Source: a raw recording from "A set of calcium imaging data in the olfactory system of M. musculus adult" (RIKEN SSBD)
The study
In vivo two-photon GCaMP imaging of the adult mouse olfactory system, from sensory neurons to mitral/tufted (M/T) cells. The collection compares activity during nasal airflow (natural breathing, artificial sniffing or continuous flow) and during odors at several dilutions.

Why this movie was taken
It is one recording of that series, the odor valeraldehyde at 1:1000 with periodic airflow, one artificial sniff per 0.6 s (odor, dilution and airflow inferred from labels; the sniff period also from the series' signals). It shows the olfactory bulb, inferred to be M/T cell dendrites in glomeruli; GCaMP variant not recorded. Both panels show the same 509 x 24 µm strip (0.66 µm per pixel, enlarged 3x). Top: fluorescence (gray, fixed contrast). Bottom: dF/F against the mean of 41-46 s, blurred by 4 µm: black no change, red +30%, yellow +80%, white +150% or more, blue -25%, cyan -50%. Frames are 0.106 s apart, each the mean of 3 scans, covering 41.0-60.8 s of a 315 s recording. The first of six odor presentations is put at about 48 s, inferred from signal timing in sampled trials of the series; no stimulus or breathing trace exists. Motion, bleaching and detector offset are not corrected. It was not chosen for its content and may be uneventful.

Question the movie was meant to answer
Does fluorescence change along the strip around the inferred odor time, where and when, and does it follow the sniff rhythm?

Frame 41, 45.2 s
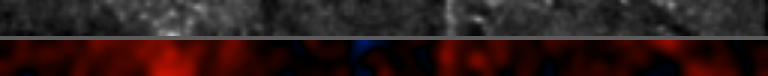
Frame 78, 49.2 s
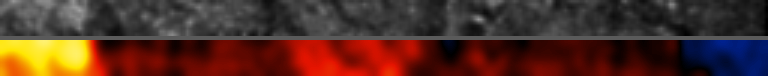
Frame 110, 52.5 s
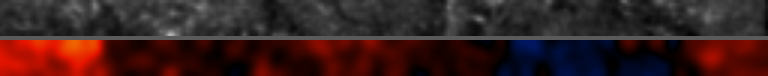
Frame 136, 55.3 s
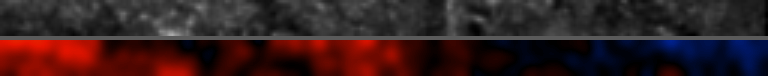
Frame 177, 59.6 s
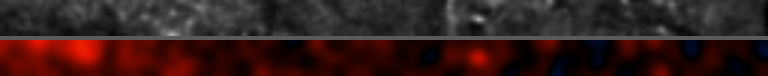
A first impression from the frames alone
Two-sniff burst collapses, then one glomerulus rebuilds to a sniff-locked plateau. Seen: the near-end tufts pass the display limit on two successive sniffs (about 49.1-50.2 s) and fall to a few percent by 51.0 s. Their pulses then grow over three sniffs (about 12, 24, 42%) and hold at 41-47% until 54.8 s. The kymograph shows the gap and the regrowth clearly. Established: adaptation and presynaptic or periglomerular inhibition reduce M/T responses on repeated sniffs, which predicts a steady decline. Inference: drive was still present during the gap and was masked for about 1-1.5 s, perhaps by GABA-B or granule-cell inhibition recruited by the strip-wide burst. Alternatively, odor arrived in two parts: an initial slug, then a weaker steady concentration seen only by the most sensitive receptor.

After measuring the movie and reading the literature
Odor burst, near-silence, then selective sniff-locked return
In one trial, after a strong burst lasting about two sniffs across a strip of mouse olfactory bulb, the odor signal nearly vanished for about a second in four of five measured regions and then returned in three of them, strongly in only one, for a cause this recording cannot identify.

What cannot be tested comes first. There is no odor sensor, valve trace, drug condition or sensory-axon imaging, and the file holds one of six presentations. The cause is therefore open.

What is seen: mitral/tufted dendrites pulse weakly with each artificial sniff. At 49.17 s all five measured regions light up for about two sniffs; the near end reaches about +155% and +172%. It falls to about +5% by 51.1 s, and its sniff peaks regrow as 11, 24 and 41%, then hold at 40-46% until 54.8 s. The reader's numbers are right. Motion, saturation and duplicates do not explain them, and averaging or blur could not create a one-second gap.

Three limits apply. The gap occurs in 4 of 5 regions, not at the far end. It is not empty at the near end, where a small rise remains at 51.29 s, and its length is one or two sniffs depending on an unknown calcium decay. The return occurs in 3 of 5 regions: strong and sustained at the near end, weak and out of step in the middle, a single pulse in the neighbour. Only near end and neighbour rise in the same frame, 51.72 s; the middle region rises 0.1-0.2 s earlier and is marginal on the fifth sniff under the slowest assumed decay.

The airflow rhythm persists in the gap. A synthetic control shows that its removal would have been detected and that halving is unlikely at the near end. This covers one cycle in two regions. It counts moderately against strong inhibition or block, but haze from the neighbour, or weak odor drive offsetting weakened airflow drive, could mimic it.

I favour a changing odor supply at 45%: a slug, then a weaker remainder. The simultaneous rise in two regions and the absence of return in the region with the largest burst fit. The gradual regrowth, the earlier middle region and the persistent far end do not fit well. Bulbar inhibition gets 22%, peripheral adaptation with recovery 20%, afterimage 10%, artefact 3%.

The source paper could not be found in the open collection. The nearest opened paper, PMC8059884, reports adapting, facilitating, suppressive and biphasic signals over successive inhalations, depending on concentration. What remains new is only the burst-gap-regrowth sequence in one glomerulus in one trial. The other five presentations and an odor-sensor trace would decide whether it is biology.

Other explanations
1. Inhibition in the bulb recruited by the burst (GABA-B, periglomerular or granule cell), the first reader's preference: about 22%. For: burst in 5 of 5 regions; a gap near 1 s is plausible; GABA-B blockade raises inhalation-driven MT glutamate signals most consistently on the second inhalation; staggered return fits release at different rates. Against: removal of the near-end rhythm is excluded and a halving is unlikely (5 of 6 linear windows and 6 of 6 quadratic windows exceed the halved control's 97.5th percentile). That rhythm could be haze from the neighbour (same phase, flat along x), so this does not dismiss inhibition.

2. Sensory-neuron adaptation or block at high concentration with recovery: about 20%. For: strong glomeruli adapt more at higher concentration; gradual regrowth at the near end. Against: full block should remove the airflow rhythm, subject to the same haze caveat.

3. Afterimage or rebound after a brief pulse: about 10%. For: signal lasts to 60.8 s. Against: steady plateau and step near 55 s. Known paper not open.

4. Motion, focus, saturation or splicing: about 3%. Against: checks.

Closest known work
Nearest opened: PMC8059884 (Moran 2021; passages). Same: mouse glomeruli, repeated inhalations, MT glutamate and calcium with adapting, facilitating, suppressive and biphasic courses; strong glomeruli adapt and weak ones facilitate more at higher concentration. Differs: burst, gap and regrowth in one glomerulus is not described in the passages read. That sequence, in one trial, is all that is left as new.

PMC8578712 (passages opened): GABA-B blockade with artificial inhalation; no such gap in passages read.

PMC8474650 (passages opened): MT output declines over presentations seconds apart, input less; slower time scale.

PMC6397952 (passages opened): MT cells respond to concentration steps within a sniff, with odor measured by photoionization detector, so an unmonitored supply change could give such a trace.

PMC4672005 (passages opened): adaptation resembles a concentration drop; no rebuild in passages read.

PMC11908152 (passages opened): non-monotonic concentration responses, not rapid adaptation.

Lecoq 2009 (PMC6666444) and Patterson 2013 (PMC3761593): not open.

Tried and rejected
My own first claim, that three glomeruli resume on one and the same sniff: withdrawn. Frame-level timing shows two together at 51.72 s and the middle one 0.1-0.2 s earlier.
My claim that the near-zero fourth sniff and the fifth-sniff return hold for every decay constant: narrowed. The fourth-sniff sum is at the baseline edge for tau 0.25 s, and the middle region's fifth sniff is marginal for tau 0.5 s.
Clipping as the cause of the two-peak burst: rejected. Motion, duplicates: rejected. Missed artificial sniff in the gap: rejected. Return in only one glomerulus: rejected.
Spill from the neighbour as the near-end plateau: unlikely, 39-63 units at the near end, 31 at its border, neighbour little changed. Haze as part of the near-end baseline rhythm: not excluded.
Processing: three-scan averaging to 0.106 s and the 4 µm blur cannot create a one-second gap or regrowth, which also appear in the unblurred-dF/F gray panel, though they limit timing to about 0.1 s and mix nearby structures. Uncorrected offset rescales dF/F values, not their order in time. The 20 s excerpt hides the other five presentations.

